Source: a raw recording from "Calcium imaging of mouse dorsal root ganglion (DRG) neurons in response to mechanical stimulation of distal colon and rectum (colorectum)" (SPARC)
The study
The authors image calcium in mouse dorsal root ganglion (DRG) neurons while stimulating the attached distal colon and rectum mechanically (distension, mucosal shear) and chemically, to characterise colorectal afferents and map where they lie across ganglia. It is part of a larger study of nociceptive neurons innervating the colorectum.

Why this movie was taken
It is one of many recordings across mice, spinal levels and stimuli. It shows the T13 DRG of a female mouse (25.9 weeks, saline group), ex vivo and still connected to the colorectum. VGLUT2 sensory neurons express GCaMP6f, which brightens when calcium rises. From the file name, the stimulus is probably graded distension (15 to 60 mmHg); onset times are not recorded. Widefield; 175 frames over about 35 s (timed from this mouse's other recordings), one kept in 12 of 2100, so brief events can be missed. Scale not recorded. Top: fluorescence, reduced in size. Bottom: same field, aligned, showing each spot's rise over baseline relative to its surroundings (black none, white 4%), lightly smoothed. It hides field-wide changes; focus shifts, movement or debris can light it up, and rings or crescents are probably dust. Only a small share of neurons serve the colon.

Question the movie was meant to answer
Do any neurons in this ganglion change calcium during the probable distension, and if so where and when?

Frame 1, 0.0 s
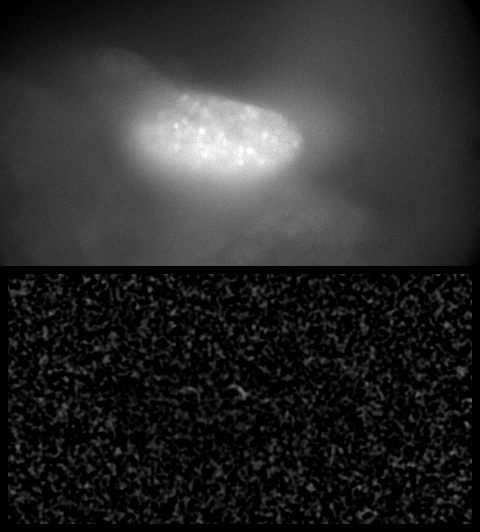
The T13 ganglion holds the cell bodies of sensory neurons whose axons run out to peripheral tissues, and a small subset should reach the colorectum through the splanchnic nerves. When the gut wall stretches, mechanosensitive channels depolarise those endings. The spikes travel to the ganglion and can invade the soma, where voltage-gated channels admit calcium and GCaMP6f brightens. In other preparations this rise takes a fraction of a second, and clearance takes longer. Pressures of 15 to 60 mmHg would span gentle filling to noxious stretch, so thresholds could separate low- from high-threshold afferents.

At present the ganglion appears to be at rest. Its neurons form a dense oval mass, with fainter tissue extending from both ends that is probably root and nerve. A scattering of somata stand out as bright points, but this static brightness may reflect more reporter, higher resting calcium or a position nearer the focal plane, so it does not mark them as colonic or active. The rise-over-baseline map shows only fine noise, plus a faint crescent within the ganglion that is more likely dust or slight movement than a round soma filling with calcium. No neuron is convincingly responding yet, and whether distension has begun is unknown.

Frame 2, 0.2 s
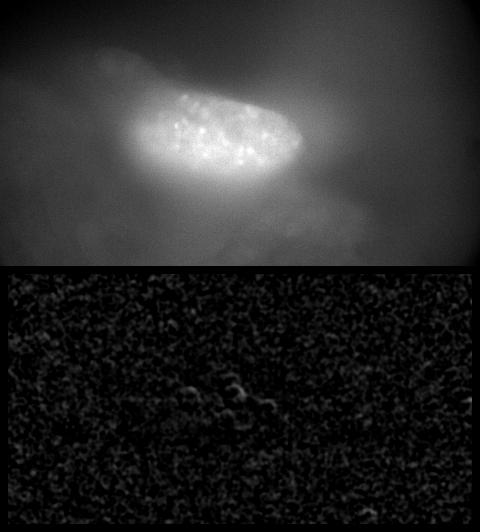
The ganglion's neurons still appear to be at rest, with no soma showing a convincing calcium rise over these 0.2 s. The bright cell bodies keep their arrangement and relative brightness. In the rise-over-baseline map, the crescent looks sharper mainly because the background noise has dropped, and a few similar arcs now stand out near it. Most arch the same way, and another appears well outside the ganglion, where no cell bodies are evident.

A neuron admitting calcium through voltage-gated channels should brighten across its soma as a filled spot, and separate neurons would have no reason to light up along matching edges. The arcs therefore more likely come from fixed dust lying under tissue that sits slightly away from its baseline position, which supports the earlier reading. The tissue did not measurably move within this interval, so nothing here shows that distension has begun. Weak firing that adds too little calcium to the soma would also go unseen.

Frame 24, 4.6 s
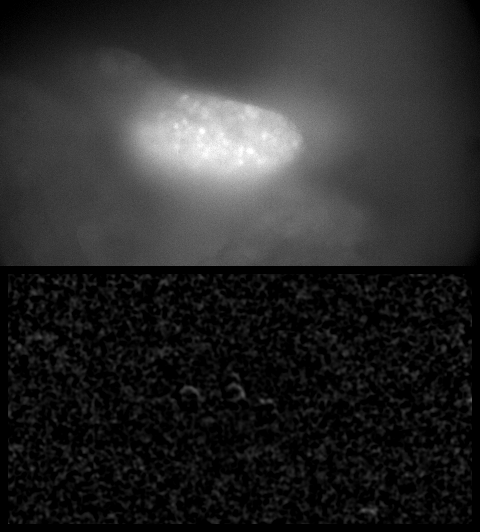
The ganglion's neurons remain quiet through 4.6 s, with no soma brightening as a filled spot and the pattern of bright and dim cell bodies unchanged. A sensory neuron that fires a burst should load its soma with calcium quickly and then clear it over a longer time. The faint arcs do neither: the clearest ones hold roughly the same place and strength for over 4 s, and the one outside the ganglion persists with them. This steadiness strengthens the reading of dust against slightly displaced tissue.

The silence could mean that distension has not begun, or that wall tension is still below the threshold of any colonic afferents in view. It could also mean that few of the visible cells serve the colon. Single spikes could still go unseen, because their small calcium rise could decay between kept frames or be diluted by out-of-focus light from neighbouring somata.

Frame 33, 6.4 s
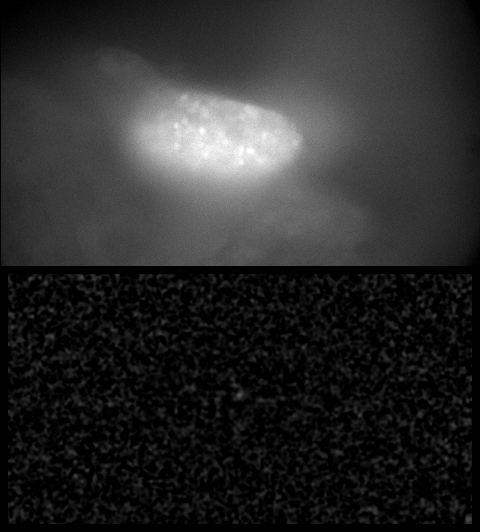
The ganglion's neurons still show no convincing calcium response, but the tissue itself has shifted. From about 4.8 s the whole ganglion moves across its long axis by roughly a fifth of a bright soma's width within about half a second, and it stays there. The arcs that had held for over 4 s weaken at the same moment, and the one outside the ganglion, where no somata are evident, fades with them. Separate neurons clearing calcium would be unlikely to dim in step with a spot that has no cell bodies, so movement of the preparation relative to fixed dust fits better. A quick shift out of a steady rest position looks more like an imposed event than slow drift, so colonic wall tension transmitted along the nerve or mesentery is possible, and distension may have begun. Nothing here measures pressure, and bath flow remains an alternative.

One faint, compact spot remains within the ganglion, beside the strongest of the former arcs. It could be the last trace of that arc or a weak calcium rise in a single soma. It barely exceeds the noise and grew out of an existing arc, so I would not call it a responding afferent unless it brightens and fills a cell body.

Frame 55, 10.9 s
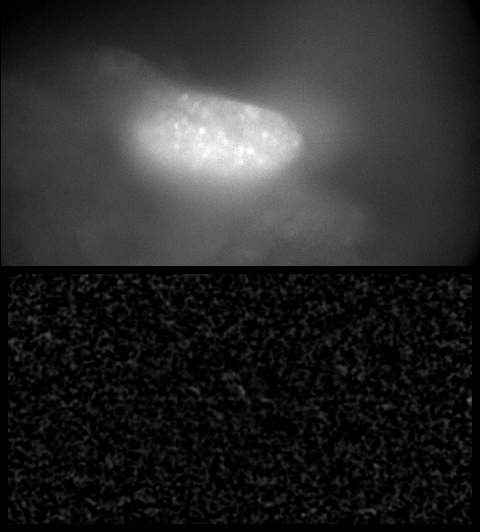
The ganglion's neurons still show no convincing calcium response by 10.9 s, but the tissue has now moved back part of the way toward its starting position. After the shift at about 4.8 s it crept slightly further the same way, then returned abruptly between 9.5 and 9.9 s. That is a displacement of about 5 s with a fairly sharp beginning and end. In the same kind of ex vivo preparation, distension is given as 5-s pressure steps (PMC6513768), so this could well be the ganglion being tugged during a first step. That is an inference from timing, since nothing in the movie reports pressure.

The one candidate from the last note has not held up. The compact spot faded into the noise by about 9.5 s without ever filling a cell body. The arched edges then came back at the same sites from 9.9 s as the tissue returned, and they persist at 10.9 s. Edges that return with the tissue's position fit dust better than an afferent firing again. The bright somata keep their pattern throughout, and weak or brief firing could still be missed.

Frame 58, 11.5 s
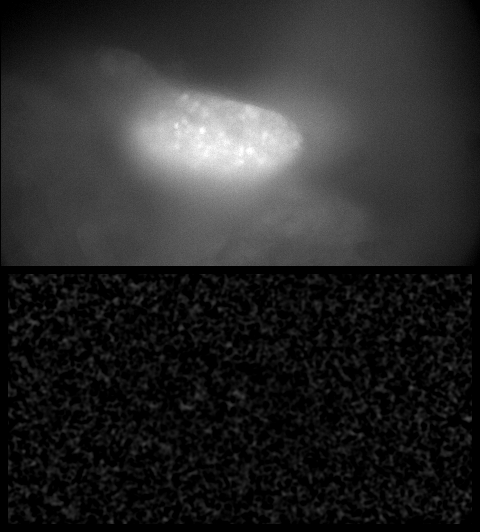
The tissue moves again, and more abruptly, while no neuron yet gives a convincing calcium response. Between 11.1 and 11.3 s the ganglion shifts across its long axis by about a quarter of a bright soma's width, in the same direction as at about 4.8 s, and it has edged a little further by 11.5 s. The paired arcs, present at 11.1 s, are mostly gone by 11.3 s. Both lose strength together within about 0.2 s, whereas a soma clearing calcium after a burst would usually dim more gradually, and unrelated cells need not do so in step. Movement therefore explains their loss.

This second shift starts about 1.4 s after the tissue returned from the first, so the movement is beginning to look like a repeated, imposed pull. A second distension step would do this through the nerve or mesentery, although pressure is not recorded.

Faint, irregular patches are left near the noise at 11.5 s. One lies beside a bright soma and became brighter as the tissue shifted. It could be the start of calcium entry in one neuron, but over a few tenths of a second it cannot be told from the edge of a displaced dust ring.

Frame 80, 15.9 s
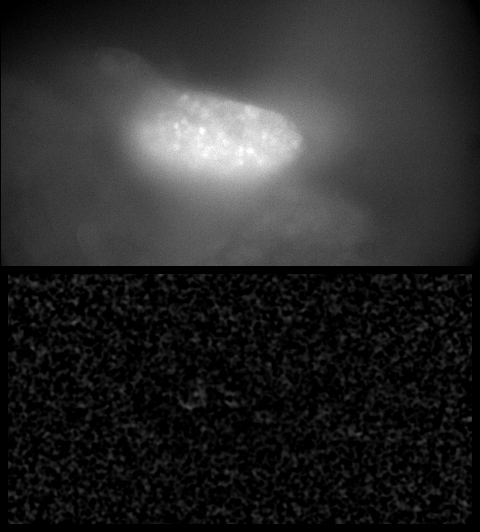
One neuron has probably taken up a little calcium, while the ganglion holds its second displaced position. The shift that began at about 11.2 s is complete by about 11.7 s and then stays steady through 15.9 s. A thin, cup-shaped edge keeps its place throughout and a fainter companion flickers near the noise, as fixed dust under displaced tissue would do.

The diffuse patch beside the edge behaves differently. Once the dust pattern is allowed for, it is a round, filled spot about as wide as a bright soma. It rises about 1% above its level just before 11 s and stays in one place on the tissue for more than 4 s. It starts within a few tenths of a second of the tissue shift. An afferent firing repeatedly at a low rate would look like this if its soma were deep or out of focus, because light from neighbouring cells would dilute the signal. In a similar preparation single spikes usually raised GCaMP6f by more than 3% (PMC6513768), so this one is weak.

A dust remnant or a local change of focus remains possible, since a dust rim crosses the same site. Whether the cell serves the colon is unknown, but it is the first candidate that fills a cell body rather than tracing a margin.

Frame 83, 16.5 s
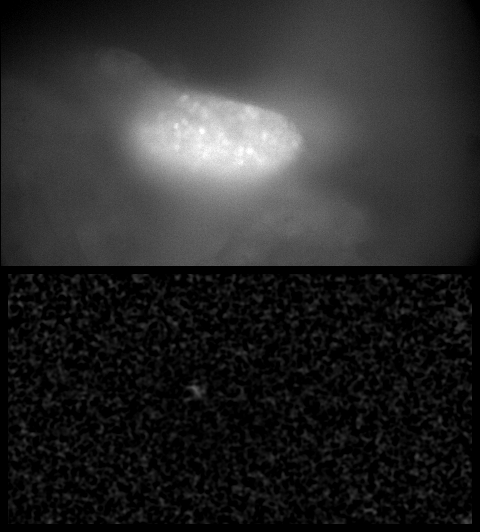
The candidate neuron keeps its raised calcium signal while the tissue beneath it moves back, which favours a real cell over dust. Between 16.1 and 16.3 s the ganglion returns most of the way to the position it held at about 10 s. That ends a displacement of about 5 s, as long as the first one. The cup-shaped edge fades at the same moment and is replaced by faint arched edges, which is the expected behaviour of fixed dust.

The patch becomes compact and easier to see by 16.5 s. Most of that change comes from the dust edge moving away, because the spot's own signal, about 1% above its level before 11 s, scarcely alters across the movement. It also stays in the same place on the tissue. A dust remnant should have moved or vanished with the edges, whereas a soma travels with the ganglion.

Two displacements of about 5 s, separated by little more than a second, are what graded distension steps pulling on the nerve or mesentery would produce. The neuron's signal began near the second shift and has outlasted it, so it may be a slowly clearing response to that step, although spontaneous firing at the same time would look alike.

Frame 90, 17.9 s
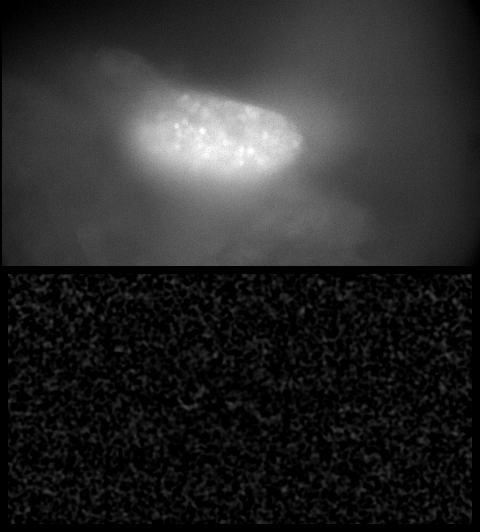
The candidate neuron still carries its weak calcium signal while the ganglion is displaced for a third time. Between 17.5 and 17.9 s the tissue shifts again to the position it held at 12 to 16 s, about 1.4 s after it had returned from there. The cup-shaped edge reappears with it at 17.9 s, in its former place. The repeat of the same shift after the same pause makes an imposed, stepwise pull more likely than drift, and further distension steps are the obvious candidate.

In the map the spot weakens from 17.3 s and is almost lost at 17.7 s. Much of that fading comes from the dust pattern passing over the cell. With the pattern allowed for, the rise is still close to 1% at 17.7 s and only starts to fall at about 17.9 s. The signal has therefore lasted nearly 7 s, which points to repeated spikes rather than a single one, if it is calcium.

The new shift brings no fresh rise in this cell and no other soma stands out. An afferent that simply encodes wall tension should have fired again, so the neuron may have adapted, or its activity may not depend on distension.

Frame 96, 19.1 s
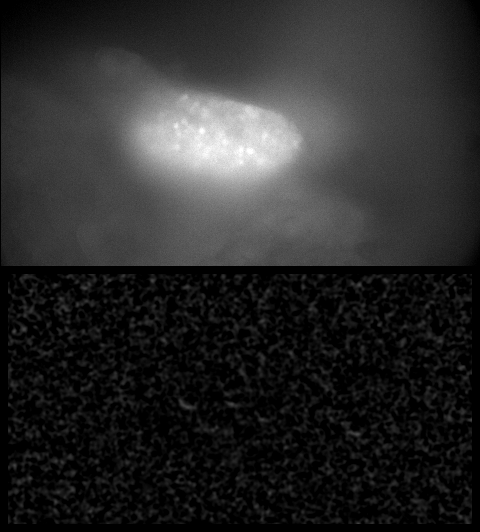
The candidate neuron now loses its signal as a soma clearing calcium would, while the ganglion stays in its third displaced position. The round spot falls from nearly 1% at 17.9 s to about 0.3% by 19.1 s. Decline over a second or so fits GCaMP6f in these cell bodies, which usually returns to baseline in 1 to 2 s (PMC6513768). The tissue did not move during this fall, and it sits just where it did at 12 to 16 s, when the spot was bright. Displacement of dust alone therefore cannot explain why the spot was present then and is fading now.

The cup-shaped edge strengthens as the tissue settles and then holds. A thinner companion edge persists beside it, and from about 18.5 s a third short edge shows beyond the ganglion's tapered end, where no cell bodies are evident. These stay thin and similarly curved, and they follow the tissue's position, so they remain best explained by dust.

No other soma fills. If this third displacement marks a stronger pull on the colon, it has not re-excited the candidate, which weakens the idea of a sustained, tension-coding afferent but allows one that adapts.

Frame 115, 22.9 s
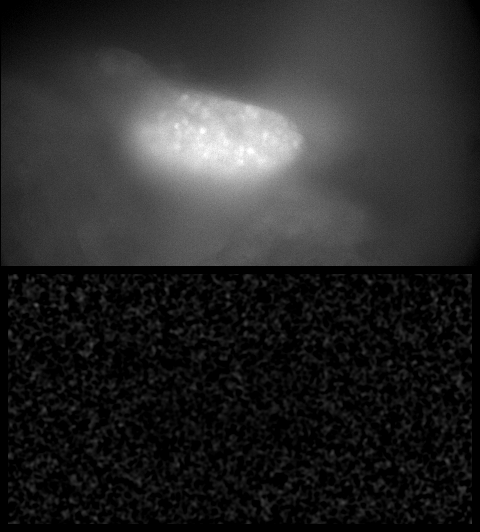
The ganglion's neurons show no new calcium response through 22.9 s, and the third displacement ends as the first two did. The tissue holds steady until 22.5 s and then returns between 22.5 and 22.9 s, about 5 s after it had shifted. The cup-shaped edge and its companion persist until that moment, look clear at 22.3 s, and are both gone by 22.9 s. Two afferents clearing calcium would not be expected to vanish together as the whole ganglion moves, without either soma ever having filled.

The main movement is across the ganglion's long axis, by about a third of a bright soma's width. Somata near the lower margin become very slightly crisper when the tissue returns, so a small tilt or depth change probably accompanies it. Three displacements of about 5 s at regular intervals are hard to explain by random bath flow and fit a timed stimulus to the colon.

The neuron that had carried a weak rise is back at its earlier level from about 19.5 s and stays there for the rest of this displaced period. No other soma stands out above the noise, although brief or out-of-focus firing could be missed.

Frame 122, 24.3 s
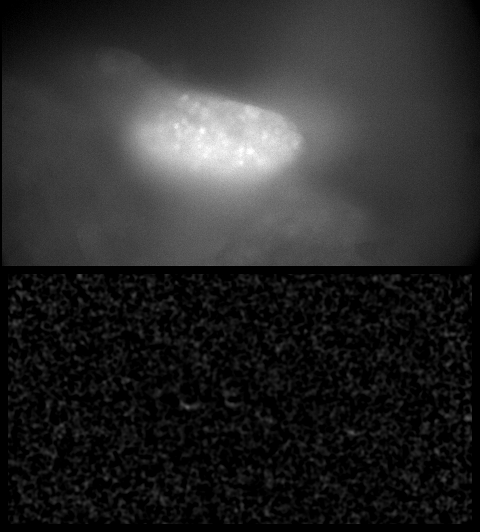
The ganglion is displaced for a fourth time, and its neurons remain without a new calcium response through 24.3 s. From 22.9 to 24.1 s the tissue rests near its returned position, where only weak arched edges show and no soma rises convincingly above the noise. Within about 0.2 s it then shifts across its long axis by roughly 40% of a bright soma's width, going slightly beyond the position of the two previous displacements. Two upward-opening, cup-shaped edges appear at once, along with a fainter short streak beyond the tapered end, where no cell bodies are evident.

Two afferents starting to fire together could also brighten this abruptly, but calcium should then fill their somata. Here only rims brighten, with darker patches beside them, as expected when tissue moves over fixed dust.

This shift begins about 6.5 s after the third one, the same interval as between the second and third. Four regular pulls would match the four pressure levels used in this type of experiment, with a larger pull at the highest pressure. On that reading the noxious step has just begun, although pressure itself is not recorded.

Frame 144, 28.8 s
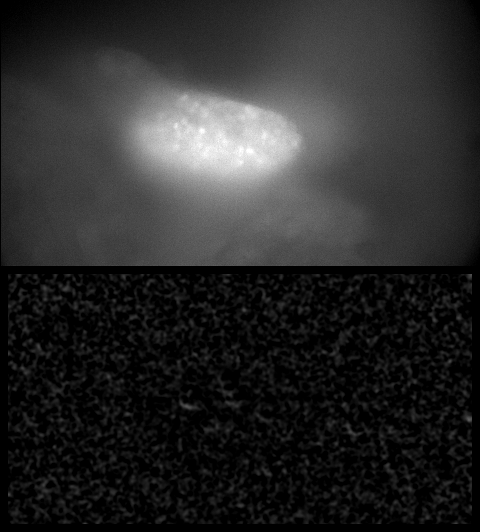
The ganglion's neurons still show no convincing calcium response through 28.8 s, while the tissue holds its fourth and furthest displacement. The two cup-shaped edges keep their places for over 4 s without filling a soma, climbing or decaying steadily. A fainter third edge shows within the ganglion nearer its tapered end from about 25.1 s and is still visible at 28.2 s. The streak beyond that end, where no cell bodies are evident, varies in strength. Afferents driven by sustained wall stretch could stay elevated this long, but their whole somata should brighten, so dust against displaced tissue still fits better.

The position is steady to 28.8 s, and somata near the lower margin are slightly softer than when the tissue is returned, as expected if the pull also tilts or lowers that side. If this is the strongest distension step, no in-focus cell in this plane answers it with a large, sustained calcium rise. The neuron that rose weakly during the second displacement stays at its baseline. High-threshold splanchnic afferents might still be firing in cells that are out of focus, or too briefly to be seen.

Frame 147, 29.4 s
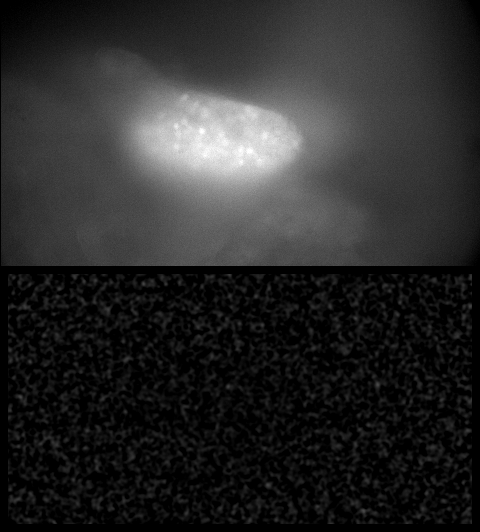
The fourth displacement ends, and the ganglion's neurons show no convincing calcium response by 29.4 s. The tissue returns across its long axis between 29.2 and 29.4 s, after about 5 s, to nearly the position it held between the earlier displacements. The two cup-shaped edges are still present at 29.0 s, dim together by 29.2 s and are lost in the noise at 29.4 s. Two afferents clearing calcium after several seconds of raised signal would usually decay more slowly, and not necessarily in step. With the edges gone, no filled soma is left behind, which weakens the idea that they were hiding sustained firing.

The ganglion has thus alternated between two main positions, with the fourth displacement reaching a little further. Somata along the lower margin look slightly crisper again, as at earlier returns, so a small change in depth or tilt probably goes with the movement. An abrupt release after a fixed time fits the end of a distension step better than a spontaneous colonic contraction, which need not start and stop on schedule. The pressure record would be needed to prove it, and weak firing could be missed.

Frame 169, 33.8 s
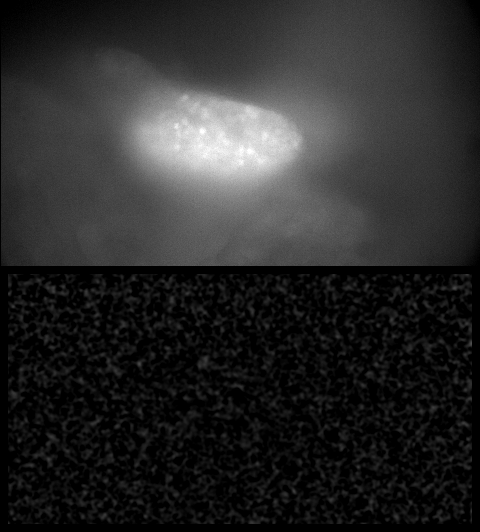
The ganglion's neurons stay quiet from 29.4 to 33.0 s, with no soma rising convincingly above the noise. The tissue rests near its returned position throughout, and faint arched edges come and go at the earlier sites, including the one well outside the ganglion. The pauses of about 1.4 s between the displacements have now been exceeded without a fifth shift, so the series of regular pulls appears to have ended at four, as a four-level distension protocol would.

A faint, compact patch appears near the ganglion's upper margin, among its somata. It rises abruptly at 33.4 s by about 1%, holds at 33.6 s and is already weaker at 33.8 s. The tissue did not move then, so a brief calcium rise in one neuron, perhaps after a single spike, is possible. However, it is irregular, only a few times the noise, and no larger than the occasional chance fluctuation elsewhere. It is also not matched by an obvious soma brightening in the fluorescence. I would not call it a responding afferent, and as it falls in the quiet period after the last displacement, it is not evidence of a response to stretch.

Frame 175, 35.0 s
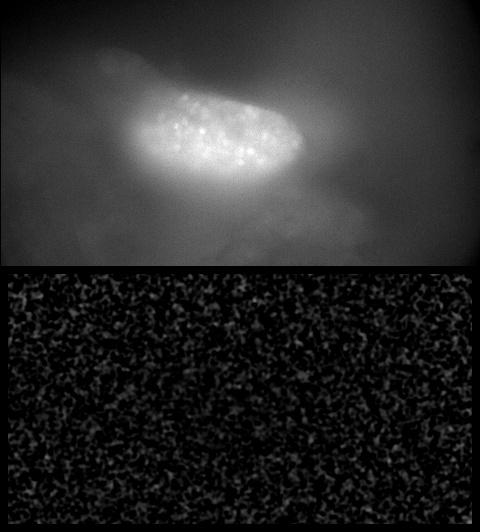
The ganglion's neurons end the recording quiet, and the last candidate does not hold up. The compact patch near the upper margin is lost in the noise by 34.0 s, without filling a cell body. A soma loaded by a burst would usually take longer to clear its calcium, so noise or a single weak calcium rise explains the patch better. The bright somata keep their pattern and the tissue does not shift again. At 35.0 s the rise-over-baseline map becomes grainier inside and outside the ganglion alike. This happens only in the last frame and matches the first one, so it comes from smoothing at the ends of the recording rather than from neurons firing together.

Over 35 s, then, the arcs are explained by the ganglion being displaced four times for about 5 s each, most likely by the distension steps. One neuron is a weak candidate: its round signal rose about 1% near 11 s, as the second displacement began, and cleared by about 19.5 s. It did not rise again at the third or fourth, so its link to colonic stretch is unproven. Probably few visible cells serve the colon, and brief, weak or out-of-focus responses could have been missed.

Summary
The T13 ganglion holds sensory neuron cell bodies, a few of which probably serve the colorectum. Wall stretch should open mechanosensitive channels in their endings. Spikes that invade the soma should then admit calcium, brightening GCaMP6f across the cell body. No soma did this strongly over 35 s, and the bright cell bodies kept their pattern. One weak candidate did appear among them.

What changed most was tissue position. The ganglion was displaced four times across its long axis, by up to about 40% of a bright soma's width, at about 4.8 to 9.6, 11.2 to 16.2, 17.7 to 22.6 and 24.2 to 29.3 s. The first was partly gradual, the others abrupt, and the fourth reached furthest. Arched edges (0.0 to about 6 s and, more weakly, in each pause and after 29.4 s) and cup-shaped edges (during the second to fourth displacements) are opposite margins of the same fixed dust. The map's grain at 0.0 and 35.0 s comes from smoothing at the recording's ends.

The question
Timing: the movie probably does show when the distension occurred. Four displacements of about 5 s match the four 5-s pressure steps used in this type of preparation (PMC6513768). A companion recording of the same ganglion at another depth shows the same sequence to within about half a second. This is inference, because pressure is not recorded.

Neurons: one soma-sized, round spot beside a bright soma rose about 1% at about 11 s, as the second displacement began. It stayed up to nearly 18 s, while the tissue moved back beneath it, and cleared by about 19.5 s. It was missing when the tissue returned to the same displaced position at 18 to 22 s, so dust displacement alone does not explain it. It is a probable calcium rise, but a weak one. It did not recur at the third or fourth displacement and was not seen in the companion recording, so I cannot call it a proven colonic responder. The compact spots at 6.4 and 33.4 to 33.8 s do not stand out from dust or noise. No in-focus cell gave a large, sustained rise during any displacement. Brief, weak or out-of-focus responses, or one shared across the field, cannot be excluded, and silence does not show that T13 lacks distension-sensitive afferents.

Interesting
1. The ganglion moved on a schedule. I am confident of the movement and its regular timing, and fairly confident that distension drives it, through the nerve, mesentery or fluid line. Mesenteric endings make up about half of mechanosensitive splanchnic afferents (PMC6288476), so a mesenteric pull could itself be a stimulus. Recording pressure alongside, or slackening the nerve and mesentery, would test this.

2. The candidate neuron answered one displacement at most. Mesenteric afferents often adapt rapidly to distension (PMC6288476), which could explain silence at later steps but not a rise lasting nearly 7 s, so ongoing activity unrelated to the colon is as plausible. In the companion recording a different soma, about one cell away, rose about 2% at 9.3 to 10.7 s, mostly in the pause after the first displacement. That shows cells here can signal calcium, but not that they follow pressure. Repeating the distension at each focal depth with all frames kept, and retrograde tracing from the colon, would separate these.

3. Some somata stayed brighter than their neighbours throughout. The stable difference is clear, but reporter level, resting calcium and depth could each explain it. Confocal imaging, calcium calibration and staining for neuronal subtype markers could distinguish these and show whether any serve the gut.

